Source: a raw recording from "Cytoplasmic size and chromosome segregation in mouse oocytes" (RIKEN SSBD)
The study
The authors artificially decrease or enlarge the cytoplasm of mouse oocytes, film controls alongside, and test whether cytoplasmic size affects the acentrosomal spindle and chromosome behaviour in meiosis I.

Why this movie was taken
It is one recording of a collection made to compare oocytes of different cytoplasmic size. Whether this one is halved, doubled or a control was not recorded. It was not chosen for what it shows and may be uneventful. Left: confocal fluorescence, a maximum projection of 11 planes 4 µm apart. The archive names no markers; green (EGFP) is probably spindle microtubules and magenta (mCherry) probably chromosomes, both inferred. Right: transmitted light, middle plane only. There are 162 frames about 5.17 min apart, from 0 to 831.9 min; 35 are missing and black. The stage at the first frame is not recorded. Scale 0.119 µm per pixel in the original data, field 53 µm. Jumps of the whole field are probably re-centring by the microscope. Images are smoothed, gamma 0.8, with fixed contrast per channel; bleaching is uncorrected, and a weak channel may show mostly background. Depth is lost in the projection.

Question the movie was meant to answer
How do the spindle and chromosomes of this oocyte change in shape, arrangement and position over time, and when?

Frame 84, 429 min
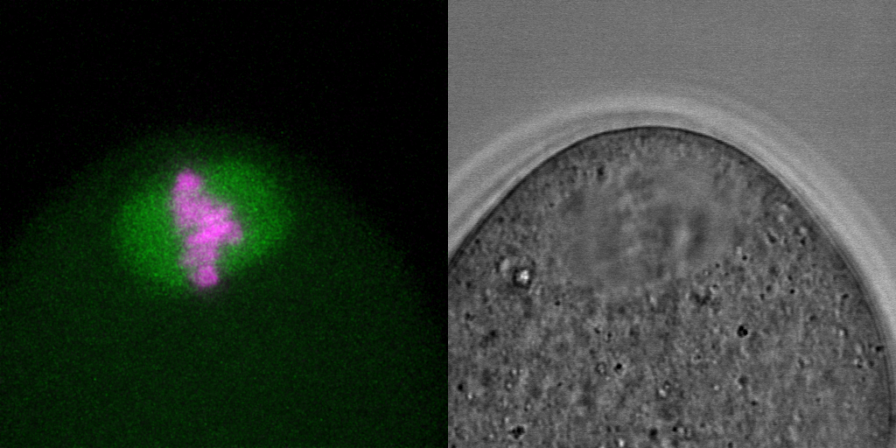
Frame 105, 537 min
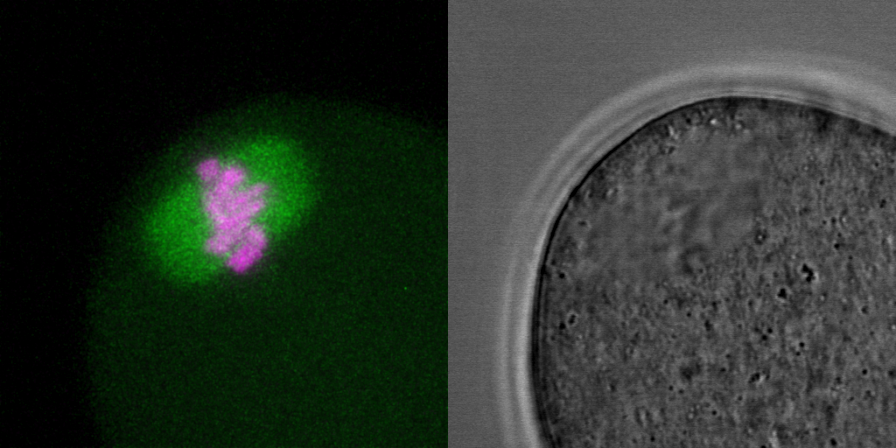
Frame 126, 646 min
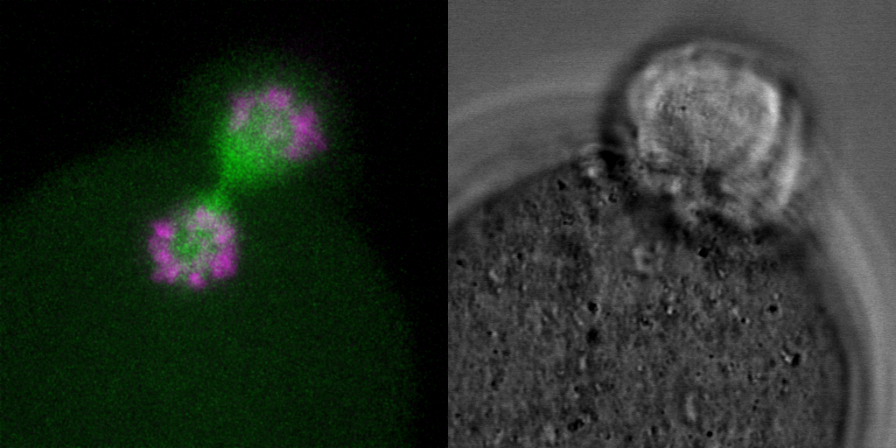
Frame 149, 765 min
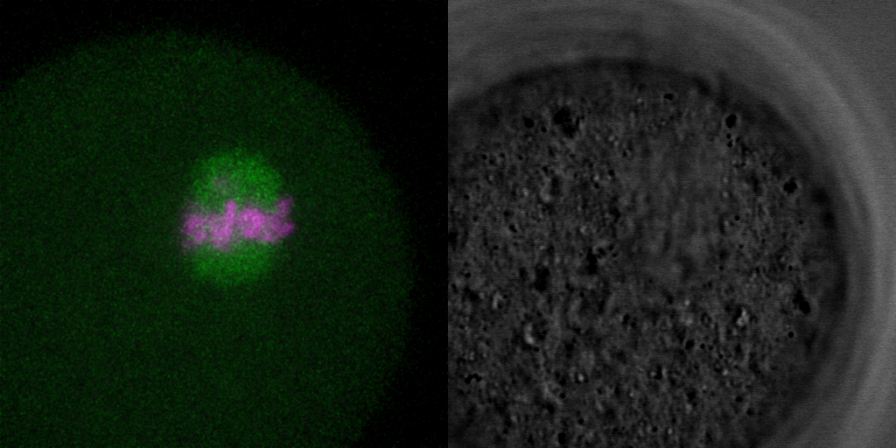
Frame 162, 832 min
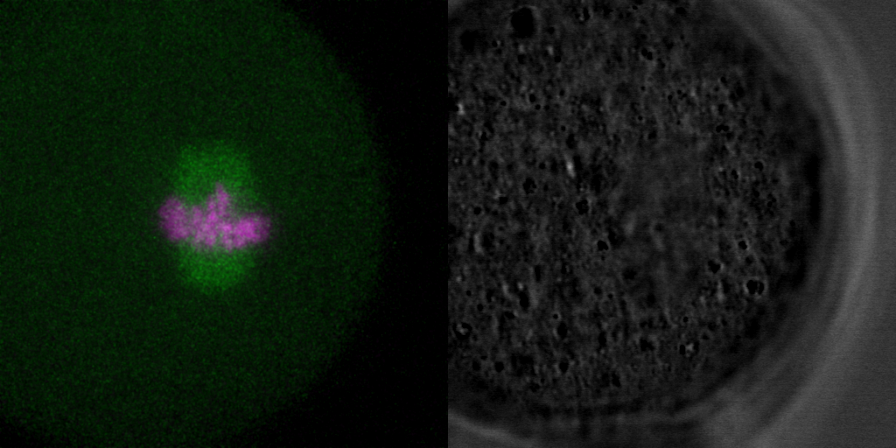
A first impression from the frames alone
The small polar body makes a longer spindle-like array, and gathers its chromosomes earlier, than the egg. Seen: by 687 min the polar body holds an elongated microtubule array about 24 µm long, with most chromosomes in its middle. The egg's spindle is then rounder with loosely scattered chromosomes. The egg's spindle is still only about 16-17 µm long at 765 min, when its plate first looks compact. At 713 min the polar body array is two microtubule lobes joined at a compact chromosome knot. Established: spindle length often scales up with cytoplasmic volume. Inference: this is an internal comparison of two unequal cytoplasms sharing a recent history, and it runs opposite to simple scaling. Possible causes are a larger inherited share of midzone microtubules, the elongated shape of the polar body, weaker focusing of ends, or tilt shortening the egg spindle. The study of cytoplasmic size may not have examined this compartment.

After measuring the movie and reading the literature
Polar body spindle briefly longer than the egg's
After its first meiotic division, this mouse egg's small polar body built a two-ended spindle that looked about one and a half times as long as the egg's, but only two of three measurable eggs showed a longer polar body spindle, it did not last in the one followed for hours, and which cell lined up its chromosomes first differed between two eggs.

First, what stands against the finding. The data are maximum projections of planes 4 µm apart with inferred markers, so true lengths, volumes and causes cannot be tested. Of three eggs whose polar body array could be measured, two show it longer than the egg's at some stage and one (L18) shows it shorter in 3 of 3 frames, though dim and perhaps tilted. Earlier gathering of chromosomes occurs in one of two eggs and is reversed in the other.

What is seen in this movie is still clear. For nearly an hour after the bridge goes, both daughters are in view. The polar body builds an array that is longer than the egg's in 7 of 7 separable frames, 22-23 µm against 15-16 µm at 682-688 min. At that moment the two sets of chromosomes are equally gathered; the polar body's central knot becomes tighter at 703 and 719 min but not at 708, always with one or two chromosomes left near the ends and with the array cut by the field edge. The egg's plate is first equally tight at 765 min.

L26, where the polar body stays in view to the end, shows what the array becomes. It begins shorter than the egg's (frames 124-126), is longer in 10 of 11 later frames, carries a sharp plate with a cluster held near one pole, and shortens to 17-18 µm as that cluster joins and the cell rounds up, beside an egg spindle of 18.4-18.7 µm. There the egg forms its plate about 40-50 min before the polar body's central plate, and well over 100 min before the polar body's last chromosomes join.

The array therefore looks like a true spindle in two eggs, and the extra length like a passing stage, not a size rule. The cause is untested. More green signal on the polar body side as the bridge thinned fits inherited microtubules, but it is one egg and a gamma-adjusted image; cell shape and ordinary early elongation are equally open.

Projection could account for part of the contrast. An egg spindle in L41 reads near 14 µm end-on and 25 µm side-on. At 765 min the main egg's plate is near edge-on, which by simple geometry allows at most about 18 µm, still below the polar body's 22-23; no such bound exists while both are visible.

The nearest paper opened (PMC4728387) already concludes that cytoplasmic content, not volume, sets meiotic spindle size in mammals. What would remain new is a transient longer array in the polar body of some eggs. The source paper could not be read, and the searches covered titles and abstracts only.

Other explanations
1. Tilt or projection shortens the egg spindle or the other way round. Could have produced much of the contrast. At 682-713 min the egg plate is not edge-on, so tilt is unbounded then; in L41 an egg spindle near 14 µm end-on later reads 24.7 µm. Against as sole cause: at 765 min the egg plate is near edge-on (SD 1.4, width 10.8 µm); treating it as a disc, my arithmetic limits tilt to about 31 degrees and true length to about 18 µm, below 22-23 µm. That is one later time point. 30%.
2. Midzone remnant on degenerating chromatin. Against: the bridge vanishes, chromosomes spread then regroup in the new array; in L26 a plate persists from about frame 148 to 199 and stray chromosomes join it. 10%. Some inherited microtubules are likely.
3. Small cytoplasm aligns chromosomes sooner. Against: in L26 the egg reaches an interquartile spread of 2.1-2.2 µm at 667-677 min, the PB's central plate 1.7 at 716 min, and its stray chromosomes are in only by about 799-823 min. So 1 for, 1 against. 10%.
4. Ordinary elongation early in meiosis II, seen at different phases in the two cells. For: L26's egg spindle is 17.9 µm at frame 128 then 15.3-16; L18's egg is 19-20 µm at 145-146, though cut by the edge. Against as sole cause: the main egg stays 14-17 µm in every frame measured cleanly from 132 (frame 131 unmeasurable because merged). 40%, overlapping with the best reading.
5. Threshold effect of brightness. Against in the main movie: PB dimmer (mean 76 vs 97) yet longer, and relative thresholds agree. In L26 the PB is brighter, so a fixed threshold could add to its length there, but relative thresholds still give 16.9-18.9 vs 15.2-15.3 µm at frames 142 and 148. In L18 the PB is dim, so its shortness may be under-measured. 5%.

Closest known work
Nearest, opened: PMC4728387, mouse/pig germinal vesicle exchange, concludes that ooplasmic components, not volume, determine spindle size in mammalian oocytes. Same: length need not follow cell size. Differs: eggs across species, not an egg and its polar body. Left as new: only a transient longer polar body array in 2 of 3 eggs, cause untested.
PMC7341875 (passages opened): spindle length and midzone motion govern polar body size; passages returned do not measure a later polar body spindle.
PMC7253481 (passages opened) and PMC6168559 (opened, no match to my phrases): related meiosis work, no polar body spindle passage returned.
PMC12800424 (abstract only): altered cytoplasm and ploidy in embryos.
Ten title/abstract searches found no direct comparison. That first polar bodies can hold chromosomes on a spindle is from memory, unverified in print here.

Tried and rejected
Watershed splits the PB array at its chromosome band in frames 133 and 136-139, so fixed thresholds were used there. An earlier chromosome measure limited to pixels inside the green mask made the PB look more aligned than it is, because stray chromosomes fell outside; it was replaced by one measure applied to both cells and both movies, which removed the difference at 682-688 min. Merged frames 130-132 give no clean egg length by fixed threshold. Cell extents near 35 µm in a check run into a neighbouring egg and were ignored. The round polar body with scattered chromosomes in L18 was excluded: it is present while L18's own bridge still exists. The rule 'smaller cell aligns sooner' was rejected.

